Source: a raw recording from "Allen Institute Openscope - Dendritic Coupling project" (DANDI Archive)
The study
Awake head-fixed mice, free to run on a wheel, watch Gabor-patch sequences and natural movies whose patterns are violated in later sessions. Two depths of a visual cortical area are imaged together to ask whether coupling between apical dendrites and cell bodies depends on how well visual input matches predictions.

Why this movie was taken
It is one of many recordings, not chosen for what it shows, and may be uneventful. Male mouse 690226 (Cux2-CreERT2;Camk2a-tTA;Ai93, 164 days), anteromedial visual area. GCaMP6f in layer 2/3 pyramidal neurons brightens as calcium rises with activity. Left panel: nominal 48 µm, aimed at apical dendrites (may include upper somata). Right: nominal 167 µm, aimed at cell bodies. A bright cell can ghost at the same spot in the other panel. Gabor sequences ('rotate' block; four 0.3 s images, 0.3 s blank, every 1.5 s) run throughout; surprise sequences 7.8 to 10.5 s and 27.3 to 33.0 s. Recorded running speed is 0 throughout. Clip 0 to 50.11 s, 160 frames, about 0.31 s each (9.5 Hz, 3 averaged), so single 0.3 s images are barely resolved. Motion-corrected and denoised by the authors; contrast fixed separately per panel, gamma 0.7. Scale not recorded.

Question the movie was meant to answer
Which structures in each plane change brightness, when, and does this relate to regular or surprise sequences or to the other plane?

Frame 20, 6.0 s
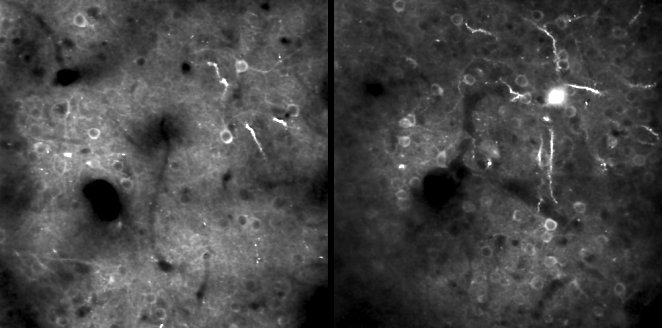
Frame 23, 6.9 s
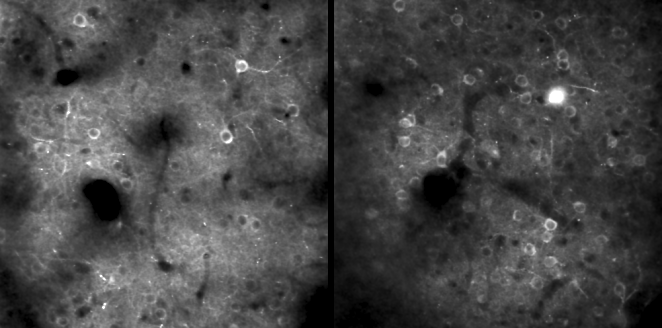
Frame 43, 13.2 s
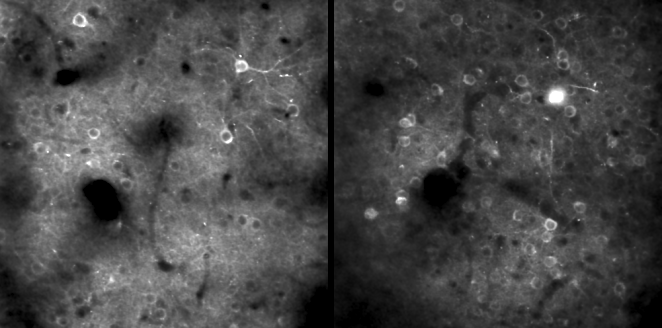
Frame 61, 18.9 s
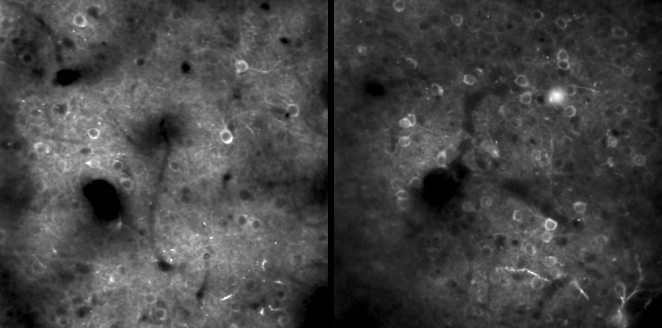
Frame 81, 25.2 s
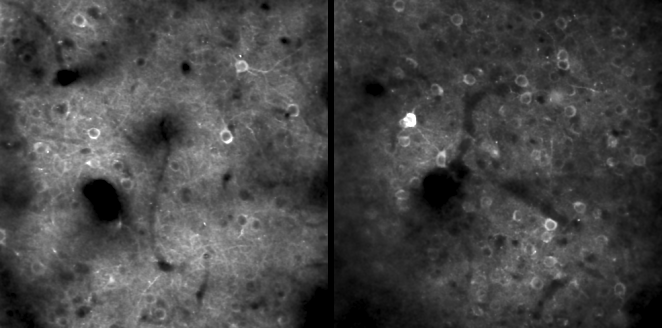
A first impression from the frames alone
Cross-plane pairing appears in neurons with diffuse somata, not in sharply ringed ones. Seen: the large neuron, whose soma is diffuse and lacks a dark nucleus, lights with shallow segments at 2.8, 6.0, 12.6, 27.7 and 39.7 s. The field-edge neuron (18.9 s, soma still glowing and blurred at 19.9 s) and the 38.4 s neuron also pair with shallow branches and have poorly resolved somata. In-focus ringed somata that become very bright (vessel-side cell and neighbour at 24.3, 37.5 and 45.1 s) show long deep processes at most and no shallow flare. Inference: the paired somata may lie outside the 167 µm plane, probably below it, so the 'deep' signal would come largely from apical or oblique dendrites crossing that plane. The apparent soma-tuft pairing would then be partly dendrite-dendrite pairing. Alternatively, these cells may be a distinct high-calcium or heavily expressing group. Either reading affects how coupling is measured in this design. Only three paired cells are seen, and two lie in dim or edge regions.

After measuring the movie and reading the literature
Three blurred deep neurons flash with shallow dendrites
In one mouse, three deep neurons with blurred cell bodies flash together with dendrites near the brain surface, but some sharply focused neurons also have small matching surface flashes, so blur alone does not separate linked from unlinked cells.

The tests that would settle this, a z-stack for soma depth and tracing of each branch to its cell, cannot be run here. The screen that could be run found no association between blur and pairing (60 deep regions, Fisher p 0.54), though it is weak.

The first reader proposed that deep neurons matched by shallow dendrites have diffuse cell bodies, whereas sharply ringed cells do not pair. The first half holds for 3 of 3 named cells. The large neuron lights with the same shallow branches in 6 of 6 events; the field-edge neuron in 2 of 2, including one at about 7.2 s that was missed; the 38.4 s neuron in its one large event. All three somata are blurred (edge width 4.9 to 9.9 px, against 2.2 to 2.7 px in several very bright ringed cells). Deep and shallow branches do not overlap in this movie, but in the earlier one the 38.4 s cell's do (84 px, 7.2 expected), so some bleed-through there is possible. The same three patterns recur 15 days earlier; only the edge cell, with three events, passes a random-frame test in that movie.

The second half is too strong. Large partners are rare for ringed cells: 2 of 26 event tests, by a measure that caught only 4 of 9 paired-cell events. Yet 2 of 6 multi-event ringed cells have a small reproducible partner, one of them marginal. In the same mouse's posteromedial area a sharp soma pairs with two small shallow structures in 5 of 5 events (r 0.84 and 0.91), and in another mouse one pairs with two patches in 2 of 2 (r 0.88 and 0.90).

Why do the three cells stand out? In the main movie their deep-plane processes rise 622 to 1046 counts, against 61 to 296 in ten ringed cells. Soma defocus does not predict that. Against this, the edge cell's gap shrinks in the earlier movie (405 against up to 269), one ringed cell has a comparable bright process area, and orientation matters. Bright dendrites plus partly off-plane somata is my inference. That deep signal is mainly dendritic is not supported for the large neuron, whose soma decays slowly.

Could processing produce it? Averaging three frames (0.31 s) can merge separate events and hides order; the authors' denoising may smooth weak signals; the contrast ceiling clips the large soma. None of these makes branches at different positions repeat together. The excerpt could: 480 of 37,460 raw frames may exaggerate a three-cell rule.

The record reports no result. The nearest paper opened, PMC6974354, established cross-compartment co-activation in traced layer 5 cells; what is left as new is this small layer 2/3 case. I found no report of soma focus as a confound, in a limited search.

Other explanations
1. Off-plane somata alone: the plane cuts apical or oblique dendrites of deeper cells, so pairing is partly dendrite-dendrite (about 30% as the main reason). For: 3 of 3 named somata are blurred, and sharp branches converge over a hazy soma in the edge and 38.4 s cells. Against: the large soma keeps a plateau and slow decay while its dendrites decay fast, and a ring with a halo shows in its event images on both days; ringed cells also pair. 'Below' is unmeasured.

2. Sampling: tufts of most ringed cells cross the shallow plane as small spots, leave the field, or are too dim at 0.31 s per frame; three cells give an apparent rule (about 15% alone, and it probably contributes). For: small partners of ringed cells; no association in the screen.

3. Optical crosstalk: under 5% for the large and edge cells (overlap 0; deep rises at the large cell's shallow branch pixels about 70 to 320 counts against shallow rises of about 400 to 940). Up to 15% as a partial contributor for the 38.4 s cell (84 px overlap in the earlier movie).

4. Chance coincidence of different neurons: under 2% for the large and edge cells (6 of 6 and 2 of 2 events), about 5% for the 38.4 s cell (one event per movie, same pattern in both).

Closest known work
Nearest: PMC6974354 (passages opened). Semi-simultaneous two-plane imaging of soma, trunk and tuft in layer 5 neurons of V1. Same: compartments of one cell flash together across planes. Differs: layer 5, and cells were reconstructed from z-stacks so identity was known; the passages read say nothing on soma focus.

PMC10860604 (passages opened): same Cux2 line, similar depths and Gabor stimuli; discusses mixed coupling reports and coupling that falls with distance. Differs: not the same neurons, VisP.

PMC10192216 (passages opened): descriptor for those data; notes that dendritic regions include dendrites vertically traversing the plane. Differs: one plane per mouse.

PMC12929537 (abstract only): non-linear spatial profile of back-propagating calcium along human layer 2/3 apical dendrites, in slices.

Left as new: only the descriptive case that, in one layer 2/3 field, three conspicuous cross-plane pairs all have defocused somata, with counterexamples elsewhere.

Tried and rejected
- Raw shallow flare area per deep event: swamped by other active shallow cells; the three named cells scored only the 63rd to 99th percentile.
- NMF on joined panels: mixed coincident cells.
- Correlation maps: single-event cells gave false partners; the 38.4 s cell's area of 449 px is within its null maximum of 589.
- Shallow spot (67,153) for ringed cell (70,141): rejected, its largest rises come at other times. Spot (204,112) for (183,122): also fires without that soma.
- Ringed (202,283): coincides with widespread shallow branches at frame 87; one event, undecided.
- Ringed cells in the earlier movie: (105,106) matched 466 px against null 314 in one event, and (85,136) 104 against 90 over two events, r 0.96. Weak evidence that ringed cells can pair there; other active shallow cells were not excluded.
- other6 (30,218): its shallow partners also rise at 4 to 8 other times, so it is a weak counterexample.
- Focus-pairing screen, 60 roundish deep regions with at least two events: p 0.54, 0.47 and 0.35 at three cut-offs. It misses single-event cells and includes dendrite pieces, ghosts and neighbours.
- Not run: process brightness in the counterexample movies; link to surprise sequences.

